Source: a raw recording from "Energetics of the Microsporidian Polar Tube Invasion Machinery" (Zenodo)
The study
The authors film live spores of the microsporidian Anncaliia algerae in a polar tube firing (germination) assay, in media containing 0, 0.5, 1, 2, 3 or 4% methylcellulose, a thickener that raises viscosity; 0% is the control.

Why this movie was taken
It is one of many recordings, collected to compare polar tube firing across viscosities; this is spore 8 of the 4% condition. It has one greyscale channel of high-speed transmitted light (exact contrast method uncertain) and no fluorescent marker: brightness reflects refraction and focus. It is a single view, 25.5 µm wide by 63.7 µm high, 0.1524 µm per pixel, with 383 frames 7.59 ms apart (about 132 per second), 0 to 2.90 s. Time 0 is only the clip start; the germination trigger, its timing and the temperature are unknown. The authors cropped the clip in space and time around one spore, possibly from a longer acquisition, but many spores are in view and nothing marks which is spore 8; other spores' tubes may also appear. All frames are kept, with light smoothing and a fixed contrast curve that boosts faint detail near the background grey. Objects may leave focus.

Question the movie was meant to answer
In 4% methylcellulose, what, if anything, do the spore and its polar tube do during the clip, when, how fast and how far?

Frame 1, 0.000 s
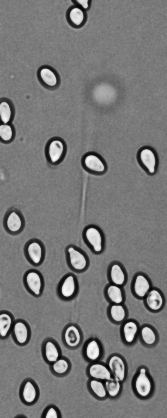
Each *Anncaliia algerae* spore is a rigid chitin- and protein-walled capsule holding one infectious sporoplasm, a coiled polar tube attached at the anterior anchoring disc, the membranous polaroplast and a posterior vacuole. From other work, germination is thought to raise osmotic pressure until the apex ruptures. The tube then shoots out within about a second or less, probably by turning inside out, and carries the sporoplasm to its tip, where it would normally enter a host cell. Methylcellulose makes the surroundings more viscous, so this assay probes how drag affects the tube's speed, length and cargo delivery.

At the clip's start, most spores look unfired: their packed contents refract strongly, giving bright, uniform interiors. A few have dark, structured interiors inside a pale rim, consistent with spores that have lost much of their contents, though firing cannot be dated from one frame. Above one such spore, a faint, nearly straight thread runs past several neighbours toward a blurred round body about 35 µm away. This is probably an extended polar tube with an expelled, out-of-focus sporoplasm at its end, so at least one firing may already be over. Several intact spores have a knobbed narrow end, but one frame cannot show whether any is about to fire.

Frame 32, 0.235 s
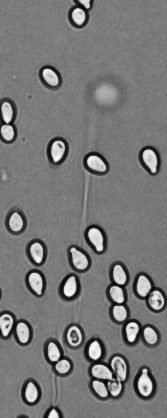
A spore cut off by the bottom edge is now firing. Its apex looks closed until about 0.08 s and carries a small protrusion at 0.12 s, so the wall and anchoring disc probably gave way around then. The polar tube reaches about 2 µm by 0.16 s and about 5 µm by 0.20 s. By 0.235 s a faint continuation has appeared beyond the neighbouring spore pair, roughly 11–12 µm from the apex. That is about 80 µm/s, then perhaps 150 µm/s or more, though the pair hides part of the path.

Internal pressure is thus still driving the tube out against the viscous medium, probably by eversion, with new tube added at the advancing tip. Its gentle bends may reflect drag or contact with the pair. The visible part of the spore remains bright, so there is no sign yet that the sporoplasm has left.

The older tube and its blurred terminal body do not extend further, supporting an earlier, completed firing. Other spores remain unfired, drifting only slightly together.

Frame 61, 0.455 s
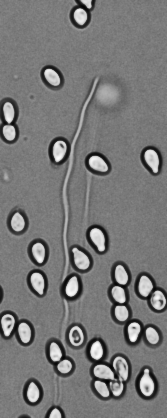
The newly fired spore drives its polar tube past the neighbouring spores to about 50 µm from its apex. The tip advances at about 230–270 µm/s until 0.31 s, slows to about 150 µm/s near 0.36 s, and is down to about 90 µm/s by 0.455 s, so extension is decelerating but has not clearly stopped.

The bends already laid down stay nearly in place while new length appears beyond them. This supports tip eversion: a shaft pushed bodily from its base would carry its bends forward. The slowing probably reflects falling driving pressure as well as growing resistance to moving tube material and fluid along a lengthening tube; the movie cannot separate these.

The tip ends beside the blurred body, but their different focus suggests different depths rather than contact. The new tip has no visible swelling and the visible part of its spore remains bright, so sporoplasm delivery is not yet evident. No other spore fires.

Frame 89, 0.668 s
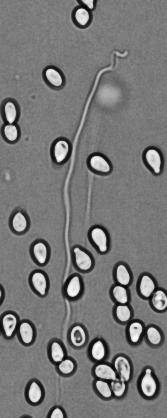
The fired spore is still extending its polar tube, but only slowly and no longer straight. It adds about 7–8 µm in 0.21 s, bringing the tube to roughly 57 µm along its path. Tip speed falls from about 35 µm/s early in the interval to about 20 µm/s by the end, a small fraction of the peak near 250 µm/s.

The tip turns aside just past its earlier position by about 0.52 s, turns sharply again by 0.56 s, and ends in a small zigzag. Each kink stays nearly in place while new tube emerges beyond it, which strengthens the case for eversion at the tip. Weakening forward drive probably leaves the slow tip easily deflected by viscous resistance, although uneven unfolding or contact with a surface could also bend it.

The tip shows no terminal swelling and the visible part of the spore stays bright, so sporoplasm delivery is still not evident. The older tube and the other spores do not change beyond the shared drift.

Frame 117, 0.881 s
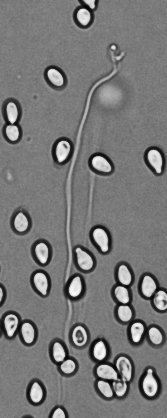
The fired spore's polar tube has nearly stopped gaining reach, and its distal part is now rearranging. The terminal zigzag folds into a tighter, overlapping cluster: the fold at its top shifts about 0.5–1 µm outward, while the free end draws back toward it. Behind the cluster, the shaft's bend becomes rounder and moves a couple of micrometres toward the spore, beyond the shared drift. This qualifies the earlier inference that kinks stay fixed, since the flexible distal tube can evidently move after it is laid down.

Residual thrust against a slow, viscously held tip probably buckles it, although elastic relaxation could also contribute. Overlap and depth changes hide whether a little new tube is still emerging.

A compact bright spot develops at the outer fold from about 0.74 s. It could be tube turning toward the viewer or an early local swelling, but it is too small to identify as sporoplasm. The visible part of the spore remains bright, so cargo delivery is still not evident, and no other spore fires.

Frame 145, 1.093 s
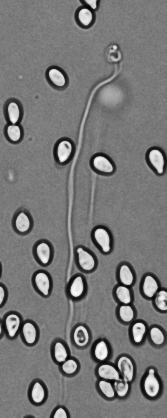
The fired spore's polar tube has stopped gaining reach, while its free end curls back on itself. The short side arm folds up toward the bright spot by about 0.95 s, closing a small ring. By 1.093 s the end is a compact coil about 2–2.5 µm across, whose outer edge scarcely moves apart from the shared drift.

The ring is only one tube-width thick around a distinct middle, so it is best read as curled tube, not as sporoplasm. Extruded tubes of this species are known to end in a "J"-shaped hook (PMC10468886), so curling may be a property of the tube's end, helped here by fading thrust and viscous resistance; the movie cannot separate these. In another microsporidian, elongation is followed by stasis while the sporoplasm passes through the tube (PMC10931468). Cargo may therefore be in transit here, unseen.

The visible part of the fired spore remains bright, so its emptying cannot be confirmed, especially as most of it lies outside the view. No other spore fires.

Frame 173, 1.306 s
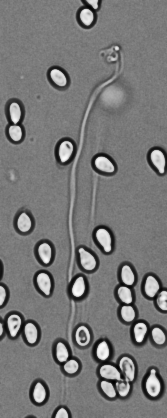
The fired spore's polar tube gains no forward reach, but its coiled distal end loosens again. From about 1.16–1.20 s, a short side arm grows out of the cluster, away from the shaft, and reaches roughly 1–1.5 µm beyond the earlier outline by 1.306 s, about 10 µm/s. The rounded outline breaks into an irregular tangle of loops and bright points, while the shaft just behind it stands clear as a curved stalk.

Residual pressure may still be everting a little tube sideways, or the coil may be uncurling as bending stress relaxes. Overlap prevents measuring true tube length, so these cannot be separated. The loops stay as narrow as the tube, so no sporoplasm has visibly emerged.

The visible part of the fired spore stays bright, giving no evidence of emptying. No other spore fires.

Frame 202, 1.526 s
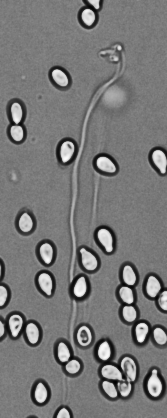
The fired spore's polar tube has essentially finished its forward reach, and only its distal tangle still moves, slowly. Measured against the shared drift, the side arm lengthens by only about 0.5 µm in 0.22 s. That is roughly 2 µm/s, compared with about 10 µm/s in the previous interval. The loops beside it open into a flatter, forked outline, while the bright outer fold and curved stalk stay nearly in place.

This decay could mean that thrust is almost spent and the folded tube is relaxing against viscous drag. It does not show that pressure has gone: sporoplasm could still be moving through a tube whose outline is static, and a trickle of eversion could be hidden by overlap. The tangle does not round up or grow, so nothing has visibly emerged from it.

The long shaft keeps its bends and its length, so it shows no sign of recoil. The visible part of its spore stays bright, so emptying is still not evident, and no other spore fires.

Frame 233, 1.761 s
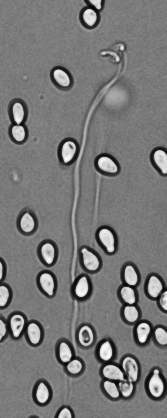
The fired spore's polar tube makes no further outward advance, and its distal end is slowly settling into a simpler shape. Measured against the shared drift, the side arm's free end and the bright outer fold barely move. Between them, the forked tangle smooths into a single curved strand, a hook a few micrometres long, most clearly from about 1.68 s onward.

The hook looks like a narrow, continuous filament, so this end is best read as folded tube with no sporoplasm outside it. The tube is probably relaxing its bends against the viscous medium, though a slight tilt or change in depth could also make overlapping loops look simpler. Nothing in the frames reports the pressure inside, so cargo may still be in transit, and true added length cannot be measured.

The long shaft keeps its path without recoil. The visible part of its spore stays bright, so there is no evidence of emptying, and no other spore fires.

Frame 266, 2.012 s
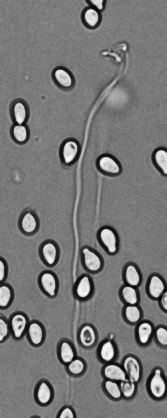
A second *Anncaliia algerae* spore starts to fire at the very end of this interval. It lies beside the dark-centred, apparently emptied spore. Its pointed apex carries no protrusion through 1.974 s, but by 2.012 s a short, bead-tipped filament projects about 1–1.5 µm from it. The apical wall and anchoring disc have therefore probably just given way, letting internal pressure push out the first of the polar tube. Emergence within about 40 ms implies an average of at least 30 µm/s so far, with peak speed still unknown. The tube leaves at a slight angle to the spore's long axis. The spore body stays bright and keeps its shape, as expected if almost all its contents are still inside.

The first tube neither extends nor recoils. Its terminal hook becomes knobbly and slightly branched again, so the smooth single strand noted earlier was not a settled shape; slow tilting or relaxation of folded tube would explain both. No sporoplasm is evident there.

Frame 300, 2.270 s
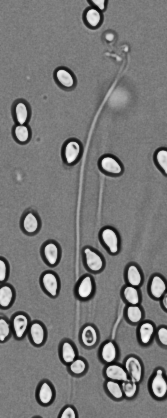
The first fired spore is now delivering its sporoplasm, about 2.1 s after its apex opened and over 1 s after its tube stopped gaining reach. A fine branch emerges from the terminal tangle from about 2.04 s and lengthens by roughly 1.5 µm by 2.186 s, about 10 µm/s, so a little tube was probably still everting or uncurling. At 2.194 s this branch abruptly swells at its tip, and the swelling becomes a round body whose bright part is about 1 µm across by 2.270 s. As it grows, the long shaft begins to straighten and lose contrast and the visible end of the spore starts to darken, as expected if cargo is leaving both. Cargo had probably been travelling while the tube looked static, as in another microsporidian, where stasis accompanies sporoplasm passage (PMC10931468).

The second spore's tube accelerates, from about 2 µm at 2.057 s to 7 µm at 2.118 s (roughly 75 µm/s), bending alongside a chain of spores. Its defocused continuation reaches about 17 µm by 2.194 s and at least 28 µm by 2.270 s, near 180 µm/s at its fastest, as the tube leaves the focal plane. Its spore stays bright, so cargo has not visibly left.

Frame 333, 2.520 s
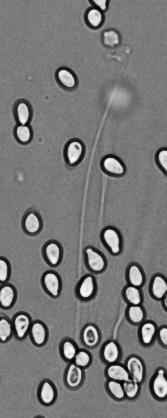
The first fired spore has now delivered its sporoplasm and is being pulled along its own tube. The expelled body's bright part grows from about 1 to 2 µm by 2.353 s, then becomes lobed with little further growth. The spore, now fully in view, has a dark, structured interior inside a pale wall by 2.353 s. That emptying confirms where the cargo came from and supports reading the other dark-centred spores as spent. The shaft loses more than half its contrast by about 2.31 s, along its whole length at once, as expected if refractive cargo has left it.

The spore travels nearly 7 µm toward its tube tip, peaking near 60 µm/s and slowing to about 15 µm/s, and comes up against the adjacent pair. The nearer of these moves about 0.4 µm before being touched, so the viscous medium probably carries it along. The shaft straightens, but the terminal tangle moves back only about 0.3 µm and the visible bends hold too little slack to supply this travel. The tube is therefore probably shortening, as reported after sporoplasm release (PMC10468886), though slack hidden in depth is not excluded.

The second spore's near-apex tube holds its path. A grey patch develops in its posterior half, possibly an enlarging vacuole, but its body stays bright, without evident delivery.

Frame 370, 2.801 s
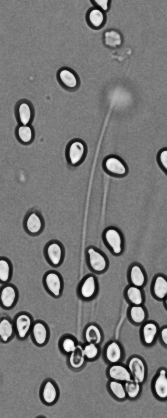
The spent first spore is still being hauled along its own tube, with enough force to wedge its unfired neighbours apart. Corrected for drift, it travels another 2.8 µm or so toward the tube tip, slowing only from about 12 to 8 µm/s, so contact with the pair did not stop it. Its apex enters the gap by about 2.61 s. The right-hand neighbour is pushed aside until it reaches the older emptied spore, and the left one is carried nearly 1 µm and tips onto its end.

The shaft keeps its gentle curve and its far end moves less than 0.2 µm toward the spore. Simple straightening of this visible curve therefore explains little of the movement, and continued tube shortening is more likely, perhaps as residual contents drain, though hidden slack remains possible. The lobed sporoplasm stays about 2.5–3 µm across, including its outline, so delivery appears essentially complete.

The second spore's visible tube holds its path. Its posterior grey patch darkens further, but the body stays bright, with no visible emptying.

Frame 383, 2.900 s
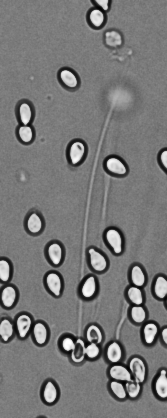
The spent first spore is still being pulled along its own tube as the clip ends, and is now threading through the gap it opened. It moves another 0.8 µm or so toward the tube tip in 0.1 s, about 8 µm/s, so the pull has hardly weakened since late in the previous interval. Its apex emerges beyond the two unfired neighbours while its middle lies between them, and both neighbours shift only slightly further. The shaft keeps its gentle curve and the sporoplasm and tangle stay in place, so continued tube shortening against a viscously held far end remains the likeliest cause. Total displacement is roughly 10–11 µm and has not visibly ended.

The second spore's visible tube is unchanged and its posterior patch is slightly darker, which would fit an enlarging vacuole or the first loss of contents. Its body remains bright about 0.9 s after its apex opened. The first spore took about 2.1 s to deliver, so the clip probably ends before this spore empties. No further spore fires.

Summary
A microsporidian spore stores a coiled polar tube and the infectious sporoplasm under pressure. When the apex opens, the tube shoots out, probably by eversion, and then conducts the sporoplasm to its far end.

One *Anncaliia algerae* spore completed this sequence. Its apex opened at about 0.08–0.12 s. The tube advanced at up to roughly 230–270 µm/s, slowed after 0.31 s and stopped gaining reach by about 0.9 s. As it slowed, its end curled and folded into a tangle, while early bends mostly stayed in place, as eversion predicts. A fine branch grew from the tangle from about 2.04 s, and sporoplasm burst from its tip at 2.194 s, its bright part reaching about 2 µm across by 2.353 s, when the spore looked empty. The shaft straightened and faded as cargo left, and the spent spore was pulled about 10–11 µm along it, wedging neighbours apart through 2.900 s.

A second spore fired between 1.974 and 2.012 s but did not visibly empty. An older tube with a blurred terminal body probably records an earlier firing.

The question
The movie answers this partly, but well for one spore. The first spore fired at about 0.1 s, extended its tube about 57 µm along its path by 0.668 s, and delivered sporoplasm from 2.194 s. Firing and arrest show in the 0.235, 0.455, 0.668 and 0.881 s frames, delivery at 2.270 and 2.520 s, and spore hauling through 2.900 s. So 4% methylcellulose did not prevent full firing or delivery here.

The second spore's tube advanced at up to about 180 µm/s and reached at least 28 µm by 2.270 s, but defocus hides its final length. Tangling and depth make lengths minimum estimates. Spore 8 is unmarked, though probably the first firer. One clip cannot show viscosity's effect: a single spore without methylcellulose in the same dataset also paused for about 1.4 s between arrest and delivery.

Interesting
1. Sporoplasm emerged over 1 s after the tube stopped gaining reach. Extension, stasis during cargo passage and later shortening are known phases in another microsporidian (PMC10931468). Here a fine branch grew just before release, so some eversion may continue late in stasis, although uncurling could look the same. Labelling nuclei and tube wall together would locate cargo during the pause and could be repeated across viscosities.

2. The spent spore was hauled towards its tube tip while the far end stayed nearly put. The tube is known to shorten after sporoplasm release (PMC10468886); it may store elastic strain, and in a host this might pull the spore closer. Movement is certain and shortening likely, since visible bends hold too little slack, though slack in depth is possible. Tracking marks along the tube in three dimensions, and stretching isolated tubes, would test this.

3. The second spore's posterior grey patch grew and darkened steadily from about 2.3 s, before visible emptying. An expanding posterior vacuole could be pushing contents forward, or the first contents may be leaving. The darkening is measurable, but the patch's identity is a guess. Vacuole-membrane dye or fast three-dimensional imaging would test it.

